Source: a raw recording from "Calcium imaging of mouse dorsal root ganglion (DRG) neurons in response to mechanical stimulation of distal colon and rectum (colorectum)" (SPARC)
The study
The mouse colorectum, spinal nerves and DRGs are kept alive together ex vivo in warm Krebs solution. The colorectum is stimulated mechanically (distension, mucosal shear) and then chemically, to characterize colorectal sensory neurons and locate them in the thoracolumbar and lumbosacral ganglia.

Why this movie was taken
It is one of many recordings across ganglia, animals and stimuli. It shows a T12 DRG of a male mouse, 20.8 weeks, zymosan group. The stimulus, inferred from the file name, is probably graded distension (15 to 60 mmHg steps); onset times are not recorded. VGLUT2 neurons express GCaMP6f (brighter when calcium rises); only a small share of a ganglion's neurons serve the colon. Top: widefield fluorescence, reduced in size. Bottom: the same field, aligned, showing each spot's rise over its baseline relative to its surroundings (black none, white 4%), lightly smoothed in space and time. It hides field-wide changes; movement, focus shifts or debris can light it up, and rings or crescents are probably dust. 175 frames, 0 to 34.8 s, one kept in 12, so brief events can be missed. Scale not recorded; the record's pixel size and frame rate do not fit this file.

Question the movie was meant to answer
Do any neurons in this ganglion change their calcium signal during the recording, and if so where and when?

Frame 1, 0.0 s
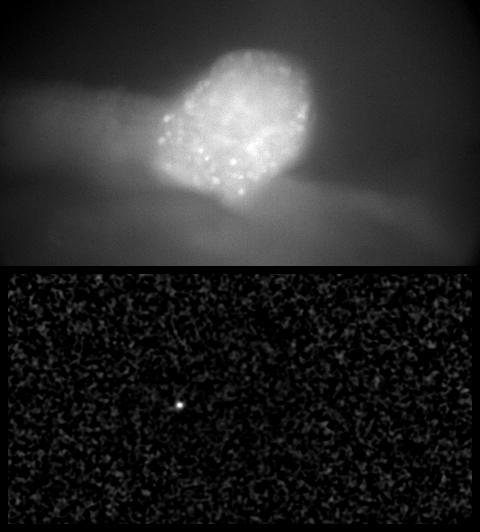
This is a T12 dorsal root ganglion, a cluster of sensory cell bodies lying along a nerve trunk, kept alive with its connection to the colorectum. Each neuron sends one axon branch to the periphery and another to the spinal cord. When the colorectal wall is stretched, mechanically gated channels in the endings of colonic afferents depolarize them, and spikes travel toward the cord. Spikes that invade the soma open voltage-gated calcium channels, and GCaMP6f brightens, then fades over roughly a second as calcium is cleared. Distension, if that is the stimulus here, should therefore pick out the few stretch-sensitive colonic neurons among many serving other tissues.

At the start, most of the ganglion is quiet relative to baseline. The bright somata scattered along its margins show resting fluorescence, which reflects GCaMP6f level as well as calcium, so brightness alone does not mean firing. One compact, soma-sized spot, inside the ganglion near the margin where the broad nerve trunk joins, is already well above its own baseline. It is probably a single neuron with raised calcium, either from spontaneous firing or from a stimulus that began before the recording. A fall and later rises would support this; one frame cannot separate them or exclude a focus artefact.

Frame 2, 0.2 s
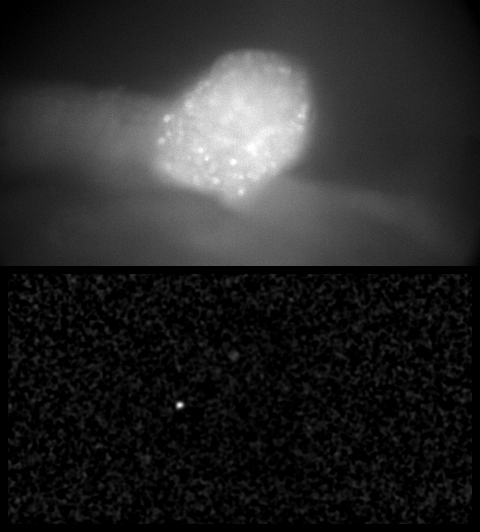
The same neuron near the broad nerve trunk still holds raised calcium, its spot compact and in the same place, with at most a slight fall that is too small to call recovery. That persistence is expected over 0.2 s: GCaMP6f and the soma's pumps and buffers take longer than this to clear a calcium load, so the signal could be the tail of an earlier burst or could be topped up by continued spiking. Nearby somata stay at baseline, which argues against a shift of the whole ganglion.

A second, much fainter and broader patch now stands just above the noise deeper in the ganglion, toward the margin away from the bright cluster of somata. It could be a neuron beginning to fire below the focal plane, where scatter would blur its signal, but a hint of it was already there in the first frame. I would not count it as a response unless it keeps growing.

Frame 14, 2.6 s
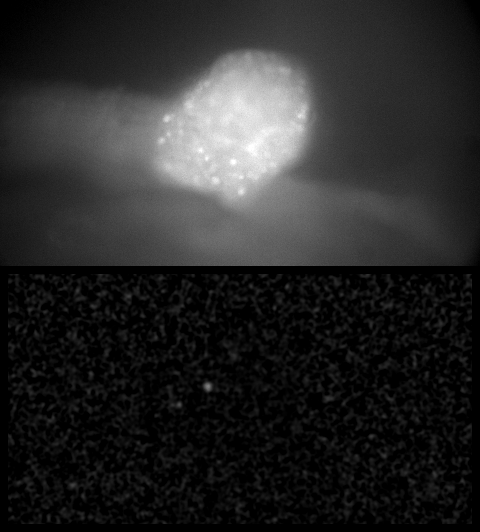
The first neuron is clearing its calcium load while a second begins to fire. Beside the nerve trunk, the first soma dims to about a third of its earlier rise without moving, which supports a calcium transient that began before the recording. Its decline over more than 2 s is slower than the second or so I suggested, and it nearly stops falling from about 2.0 s; a few late spikes could explain this, as could a large soma that buffers calcium and extrudes it slowly.

By 2.6 s another soma, farther into the ganglion, stands clearly above baseline, having been indistinguishable from noise 0.4 s earlier. This fast onset with slow decay in the first cell fits spike-driven calcium entry followed by slower pumping. Its broader outline could mean a larger cell or one lying slightly deeper. The two onsets are seconds apart, so they could reflect different stretch thresholds or independent spontaneous firing. The faint deep patch weakens only slightly and stays just above noise with no sharp rise, so I would still not count it as a response.

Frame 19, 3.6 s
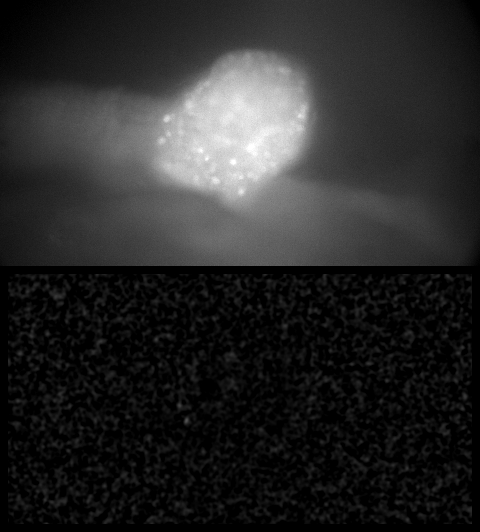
The first neuron keeps a small calcium load while the second ends a brief transient and a third soma begins to fire. The first soma, beside the nerve trunk, stays only faintly above baseline and hardly falls, slower than simple extrusion should be at this stage, so occasional spikes are probably still topping it up.

The second soma holds to 2.8 s, weakens at 3.0 s and is lost in noise by about 3.4 s, as expected after a few spikes. At 3.6 s its place is a blank patch, yet its fluorescence there is still about 2% above the level it had before the transient. The cell has not dropped below rest; the baseline it is compared with is simply set higher than its quiet level. With no shift of the ganglion either, a neuron that fired briefly is the best reading.

A third, soma-sized spot appears at 3.4 s and strengthens by 3.6 s, between the first neuron and the somata along the nearby margin. It is probably a neuron starting to take up calcium, but nothing links it to distension.

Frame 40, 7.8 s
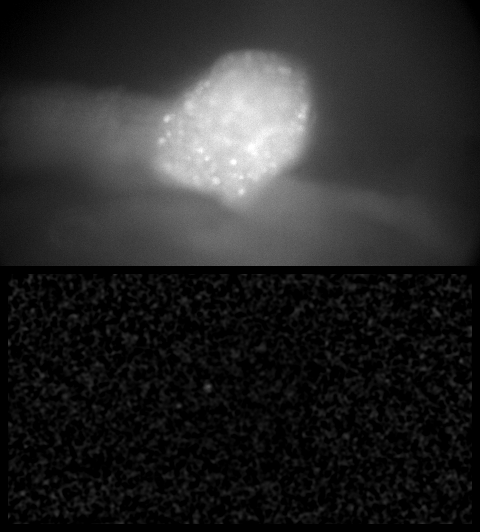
Three somata take up calcium in separate short episodes, as cells firing intermittently should. The third soma, near the first, peaks at 3.8 s and is close to noise by 4.4 s, a compact transient of about 1 s that fits a few spikes. The first neuron, beside the nerve trunk, sinks close to baseline by 4.8 s, rises again at 5.6 s, peaks at 6.0 s, is down to about a third by 7.2 s and is still faint at 7.8 s. It clears this load faster than its opening one, so the early decline was probably prolonged by continued spiking rather than by slow pumping alone.

The second, deeper neuron is not silent either. Its fluorescence makes a smaller rise that peaks near 4.5 s, falls almost to its opening level by about 5.8 s and flickers near 6.4 s; the relative display barely shows this, because its baseline for this cell lies above the quiet level. From 7.2 s the soma loads again and by 7.8 s is a clear spot in exactly its earlier place, as a fixed neuron should be.

The peaks are seconds apart, which fits independent firing, and without stimulus times none can be tied to distension.

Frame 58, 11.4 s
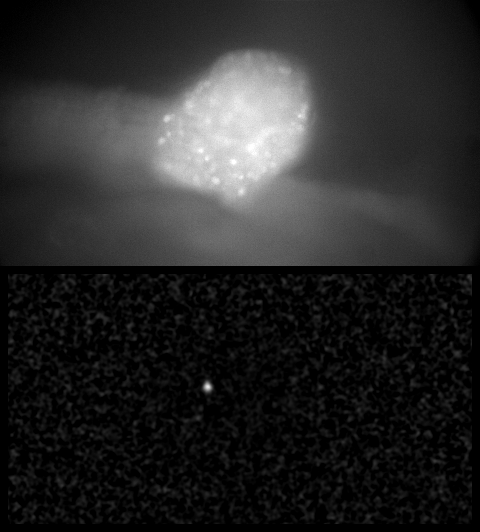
The second, deeper neuron is now the most active cell in the ganglion, with calcium held up for more than 3 s by what is probably repeated firing. Its soma brightens quickly from 7.8 s to a peak at 9.0 s, loses about a third of its signal by 9.6 s, stays raised through 10.8 s and climbs again by 11.4 s. A single load would simply decay, so the second rise implies new calcium entry. The spot stays compact and fixed while most neighbours remain quiet, as a single firing soma should.

The first neuron is at baseline from about 8.6 s, so the two are not driven in step. The third soma, which fired briefly near 3.8 s, fires again in the same place: it rises at 9.6 s, peaks at 10.0 to 10.2 s and is faint by 11.4 s, a stronger transient that fits a short burst. By 11.4 s a weak patch also appears close by, nearer the second neuron, too faint to judge.

Sustained discharge would suit a slowly adapting stretch afferent, but spontaneous bursting would look the same without stimulus times.

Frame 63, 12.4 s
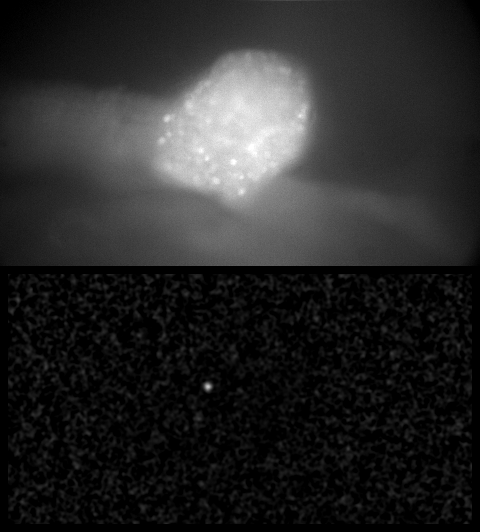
The second neuron is probably still firing, because its calcium stays high instead of clearing. Its soma holds almost level from 11.4 to 12.2 s and only at 12.4 s falls, to about four fifths of that plateau. The same cell lost about a third of its signal in 0.6 s after the 9.0 s peak, so it can clear calcium and release the indicator faster than this. Calcium entry is therefore probably keeping pace with extrusion until about 12.2 s, and the step down would fit a slowing discharge. Whether that is adaptation to a held stretch or the waning of a spontaneous burst cannot be told without stimulus times.

The spot stays compact and in place, which again favours a single cell over movement. A weak patch toward the nearby margin stays just above noise in one place for the whole second, so it may be another neuron holding a small calcium load, although it does not yet grow. The third soma finishes clearing its burst. Activity remains dominated by one cell.

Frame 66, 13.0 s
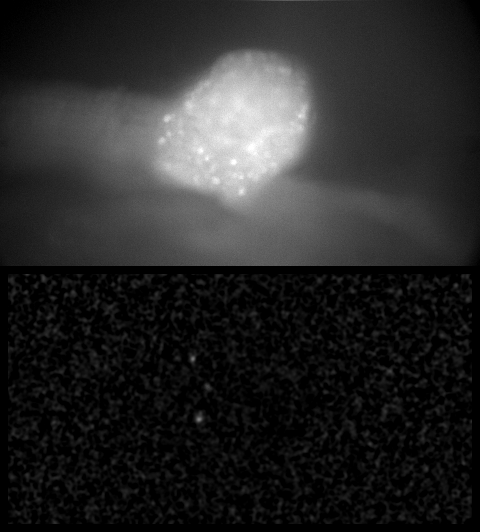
The second neuron fires much less, while two other sites begin to take up calcium. Its soma dims at every step, and by 13.0 s the part standing above the display's baseline is about a third of that at 12.4 s. A fall this fast means calcium entry no longer keeps up with extrusion. Clearance is far from complete, however: its fluorescence is still about 5% above its opening level, so sparse spikes may continue.

The faint patch toward the nearby margin strengthens at 12.6 s, is clear by 12.8 s and holds at 13.0 s as a soma-sized spot; it is probably a neuron whose low firing has sped up. Another spot, on the opposite side of the second neuron near the ganglion's edge, is faint at 12.8 s and clear at 13.0 s, too recent to be sure of.

One cell quietening as others rise argues against a uniform brightness change, and the ganglion shows no shift at this moment that could produce it. It could reflect differently timed afferents or independent bursting.

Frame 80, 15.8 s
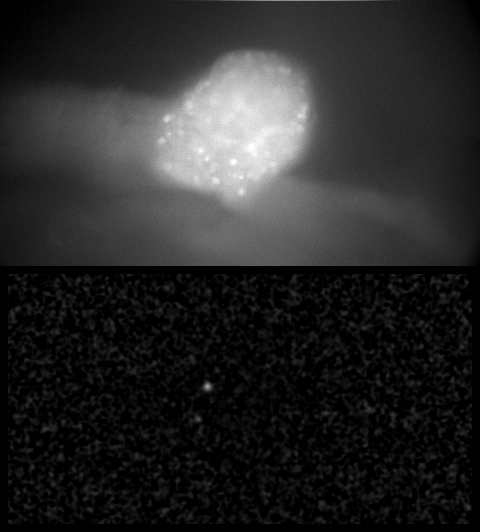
Three neurons now take up calcium in overlapping but separately timed bursts, and the second neuron has resumed firing. Its soma reaches a low point at 13.4 s, still 3 to 4% above its opening level, climbs again by 14.0 s, is bright by 14.8 s and stays high through 15.8 s with a brief dip near 15.6 s. This repeated loading and partial clearing fits bursting on top of continued sparse discharge better than one discharge adapting to a steady stretch.

The neuron toward the nearby margin is strongest around 13.4 to 14.0 s, then clears gradually to a faint remnant. The cell at the ganglion's edge weakens slightly at 13.4 s, rises sharply to its peak at 14.0 s and fades to near noise by 15.8 s, probably after a second short burst.

All three are raised together at 14.4 s, so a tilt or focus shift, which should brighten some as it dims others, is unlikely. A shared, changing stimulus could still recruit them, as could independent spontaneous firing.

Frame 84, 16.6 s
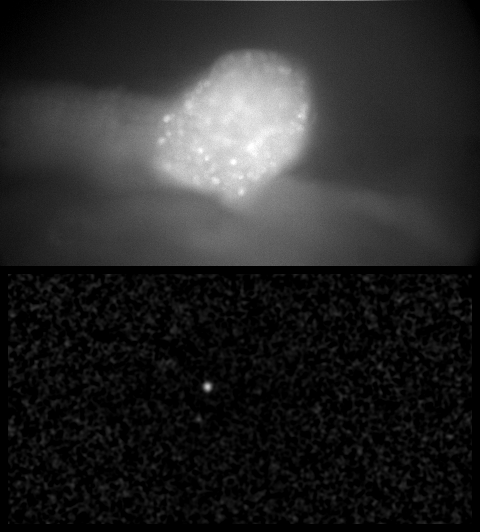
The second neuron is still loading calcium, so its renewed discharge is probably continuing or speeding up rather than adapting. Its soma climbs from 15.8 s to about 16.4 s and then levels off by 16.6 s, compact and fixed. Having cleared most of a load within about a second after 12.4 s, this cell could not hold a passive tail this high, so calcium entry must have exceeded extrusion and is now roughly matched by it. Some of the plateau could also come from indicator kinetics and the smoothing.

The neuron toward the nearby margin keeps only a faint, flickering remnant that neither clears nor rebuilds. It coincides with a soma that is bright at rest, which supports a real cell, possibly firing sparsely, though slight movement of a bright soma could leave a similar residue. The edge cell stays at noise. One neuron strengthening while the others stay low suggests separate firing patterns, but it does not rule out a common stimulus with different thresholds.

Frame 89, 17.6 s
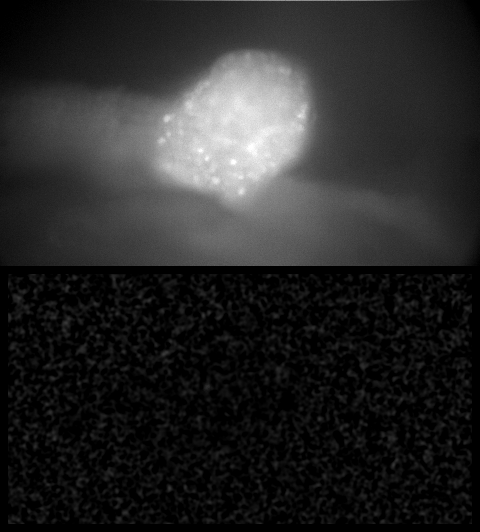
The second neuron's discharge drops sharply and part of its calcium load clears, leaving the ganglion without a strong local rise for the first time in several seconds. Its soma dims at each step from 16.6 s, by about half above the display's baseline at 17.0 s, and is barely above noise by 17.4 to 17.6 s. A smooth fall, fast at first and then slower, is what pumps, buffers and indicator unbinding should produce once few spikes reach the soma. It resembles the decline after 12.4 s, so the long plateaus before both falls did need continued calcium entry.

The cell does not return to rest. Its fluorescence levels off more than 4% above its opening level, about half of what it had at 16.4 s, so either sparse spikes continue or a slower component of clearance remains. The discharge must have slowed from about 16.4 s.

The faint remnant toward the nearby margin also sinks to near noise by about 17.2 s. Both sites quietening could mean a shared stimulus eased, but the remnant was too weak to make that timing convincing; a spontaneous burst ending would look the same.

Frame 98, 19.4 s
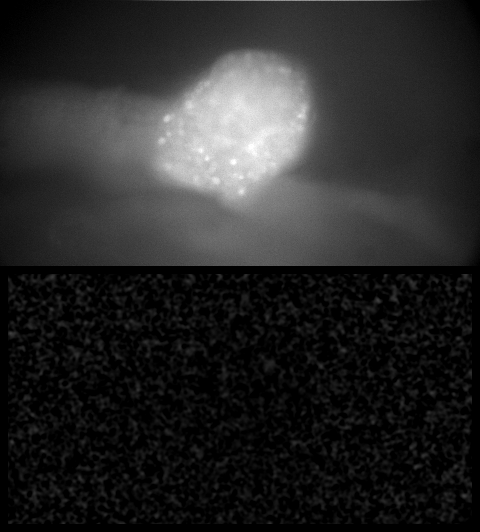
The second neuron fires one more short burst and partly clears it, while the first neuron stays silent. Its soma, in the same place as during the long discharges, begins to rise by 18.0 s, is strongest at 18.2 to 18.4 s, falls to about half by 18.8 s and is lost in noise by 19.2 s. The calcium falls without a plateau, so a few spikes probably admitted a small load that pumps and buffers then removed almost unopposed. The compact, fixed outline and quiet neighbours make movement unlikely.

This burst follows the end of the same cell's longer discharge by little more than a second. Even at 19.4 s its fluorescence remains about 3% above its opening level, lower than at any time since it became strongly active, so its firing is running down but may not have stopped. That fits a stretch afferent in a fading response or irregular spontaneous bursting. By 19.4 s no soma stands clearly above the relative baseline, and if a stretch is still being held, none of the visible cells is signalling it strongly.

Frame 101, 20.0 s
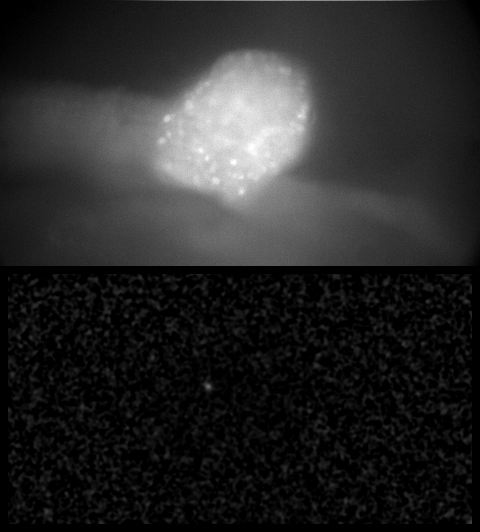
The second neuron begins to take up calcium again, ending a brief lull. Its soma is in noise through 19.6 s, shows a weak trace at 19.8 s and is a clear, compact spot by 20.0 s, in the same place as its earlier bursts. A rise over a few tenths of a second fits spikes invading the soma and opening calcium channels faster than pumps and buffers can respond. The increase is still modest, so this could be a short burst or the start of a longer discharge.

The cell fired less than 2 s earlier and had not fully cleared that load, since its fluorescence never fell below about 3% above its opening level. The upturn from that low point nevertheless requires new calcium entry rather than a lingering tail.

No other soma rises clearly with it, and the first neuron is silent. Such isolated activity argues against broad recruitment by a shared stimulus, but a single sensitive afferent responding alone remains possible.

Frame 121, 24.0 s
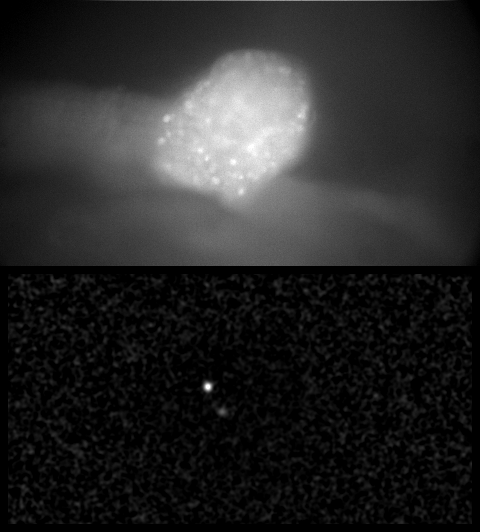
The second neuron turns its modest rise at 20.0 s into a sustained discharge lasting about 4 s. Its soma loads quickly to a peak near 21.2 to 21.4 s, dims by 22.8 s, then climbs again by 24.0 s; at both high points its fluorescence is about 10% above its opening level, the strongest so far. One calcium load would only decay, so the second climb implies new spikes and calcium entry that outpaces extrusion. The spot stays compact and fixed, as a single soma should, and the first neuron stays silent.

A weaker spot farther into the ganglion, about four soma widths from the second neuron, is barely detectable at 21.4 s, clear by 22.0 s, and still raised but slightly fading at 24.0 s. It is another, separate neuron that has newly begun to fire. Its onset during the stronger cell's discharge would suit a shared stimulus reaching a second threshold. Yet it fades while its neighbour recovers, so the two are not locked together, and independent bursting remains as plausible.

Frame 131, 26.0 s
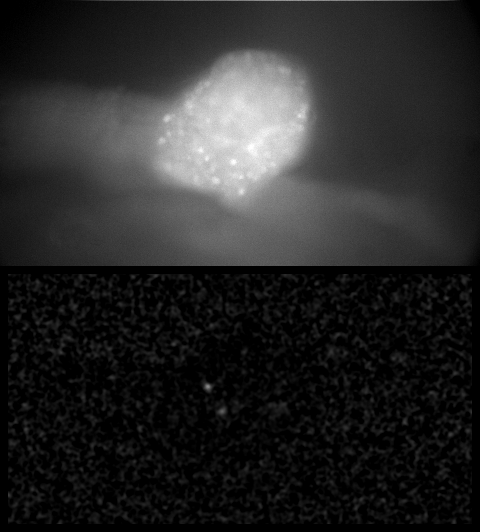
The second neuron finishes its second climb and begins to clear its calcium, while the deeper neuron holds a small, fairly steady load. The second soma is strongest around 24.4 to 24.6 s, at over 11% above its opening level, then dims at each step; by 26.0 s it has lost more than half of what stood above the display's baseline, and about 40% of its full rise. Earlier discharges in this cell dropped faster once they ended, so the slow start to the decline suggests that spiking thinned out before it stopped, although clipping at the display's 4% limit could hide part of the early fall.

The deeper soma varies only a little through all of this, so the fading I noted at 24.0 s did not continue. Its calcium has now stayed up for about 4 s, far longer than a single small load should last, which fits sparse continued firing. The two cells again follow different courses, as independent bursting or different adaptation to a shared stretch would produce.

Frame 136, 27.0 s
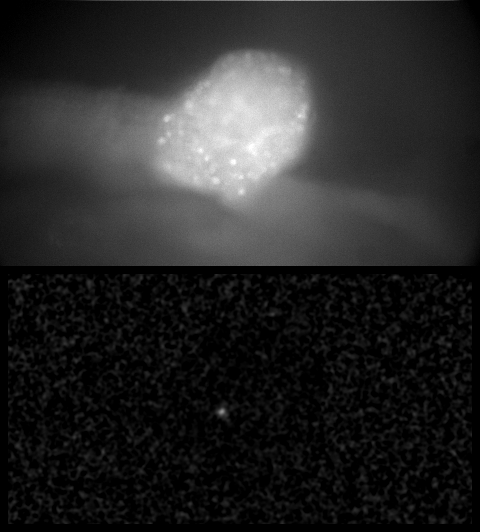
The second neuron sheds most of its calcium rise while the deeper neuron takes up more, so the balance of activity passes from one cell to the other. The second soma dims at each step, is a trace by 26.6 s and lost in noise by 26.8 to 27.0 s, as expected when few spikes oppose extrusion. Its fluorescence settles about 3.5% above its opening level, so clearance is again incomplete.

The deeper soma strengthens gradually over the same second and by 27.0 s is the only clear local rise, compact and fixed. Calcium entry must now exceed removal, so the sparse firing I inferred at 26.0 s has probably sped up. The slow climb suggests a modest increase in spike rate rather than a sudden dense burst.

Opposite changes in two nearby cells make a shared brightness shift unlikely. They do not show that one inhibits the other: DRG somata lack conventional synapses, so differently timed peripheral inputs or independent bursting are simpler explanations, and a slight tilt in focus is not fully excluded.

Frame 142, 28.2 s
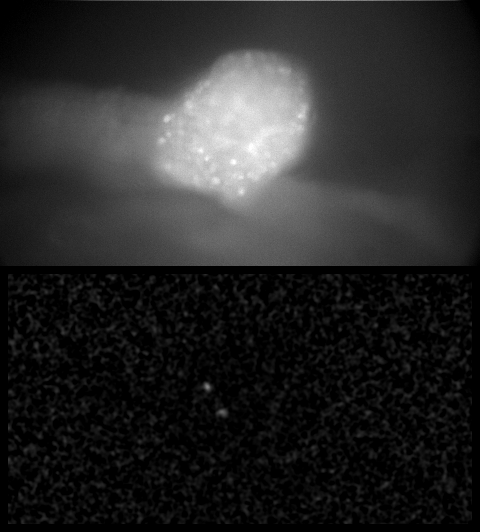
The second neuron fires a new burst while the deeper neuron's discharge starts to wane. The second soma is in noise at 27.6 s, visible at 27.8 s, strongest at 28.0 s and slightly weaker by 28.2 s, in exactly the place of its earlier discharges. Such a fast onset fits a few spikes admitting calcium faster than pumps can remove it. The cell had sunk to its low point less than a second earlier, still a few per cent above its opening level, so this is another burst in a neuron that never fully quietened.

The deeper soma fades only slightly to about 27.8 s, then more clearly, so its climb to 27.0 s became a plateau rather than a growing discharge. Calcium removal now probably exceeds entry. By 28.2 s its outline is broader and crescent-like, which at this signal strength may be no more than noise.

The two cells again overlap without rising together, which fits independent bursting or different stretch sensitivities.

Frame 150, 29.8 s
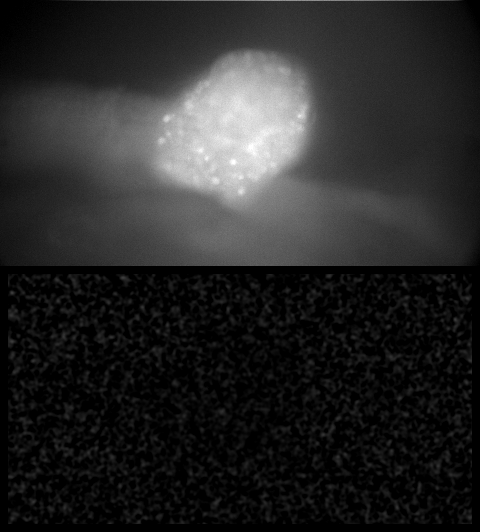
Both active neurons reduce their firing and clear much of their calcium, leaving no soma clearly above the relative baseline by 29.8 s. The second neuron holds its rise through 28.8 s, so the slight weakening at 28.2 s did not end its burst, and further spikes probably kept admitting calcium. It then drops quickly, to a trace by 29.2 to 29.4 s and into noise by 29.6 s, as expected when pumps and buffers work nearly unopposed. As in its earlier pauses, its fluorescence stops falling about 3% above its opening level.

The deeper soma declines more gradually, remaining visible at 29.2 s and almost lost by 29.8 s. Sparse late spikes could stretch its decay, as could slower extrusion in that cell. Its spot shrinks back to a compact shape in the same place, so the crescent at 28.2 s was probably noise rather than a neighbouring cell.

Falling quiet within about half a second of each other could mean a shared stimulus eased, but their different time courses fit separately ending bursts equally well.

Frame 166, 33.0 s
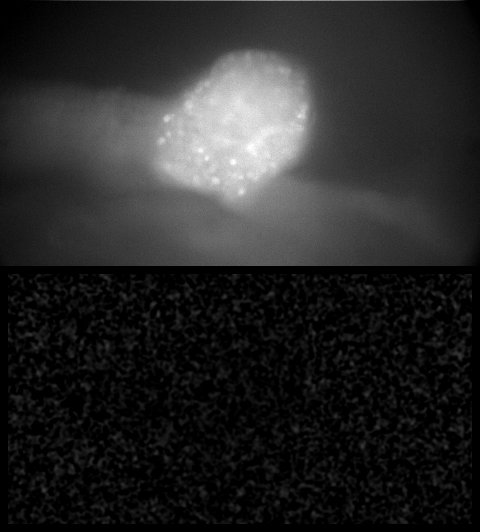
The second neuron fires one more short burst, and then at last gives up the calcium it has held throughout its bursting. Its soma is in noise at 29.8 s, compact and clear by 30.4 s, slightly weaker at 30.8 s and gone by 31.4 s. The modest rise without a plateau fits a few spikes. What follows differs from the earlier pauses: instead of levelling off, its fluorescence keeps falling, from about 4% above its opening level at 31.4 s to little more than 1% by 33.0 s, the lowest since its long activity began near 7 s. The spikes that probably kept it topped up between bursts have therefore become rare or stopped.

The deeper neuron does not rise with this burst and keeps at most a faint remnant, so the near-simultaneous quiet at 29.8 s was not followed by a shared restart. This slightly favours separately timed bursts over a common stimulus easing and returning.

From 31.4 to 33.0 s no soma stands clearly above noise. Any remaining firing must be too sparse to raise calcium detectably; a stimulus ending or an ordinary pause between spontaneous bursts would look the same.

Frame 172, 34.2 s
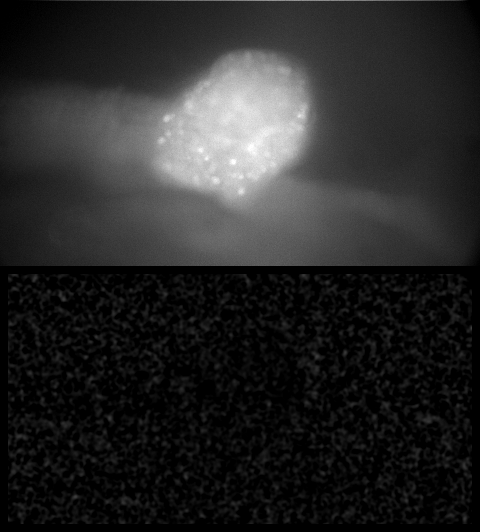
The ganglion stays silent: from 33.0 to 34.2 s no soma rises above noise, so the pause that began at 31.4 s now approaches 3 s, the longest in the recording. Calcium extrusion evidently keeps up with any remaining entry, although isolated spikes could fall below detection. The somata along the margins still show resting fluorescence and the ganglion keeps its position, so loss of focus or of indicator is an unlikely reason for the quiet.

A patch that stays darker than the surrounding noise coincides exactly with the second neuron. Its fluorescence is now only about 1% above its opening level, while the baseline used for comparison includes its many seconds of activity, so the cell looks low simply because it is quiet.

This longer pause, together with the fuller clearance, makes a stimulus that has eased somewhat more plausible than at earlier pauses, but irregular spontaneous bursting can also leave gaps of this length.

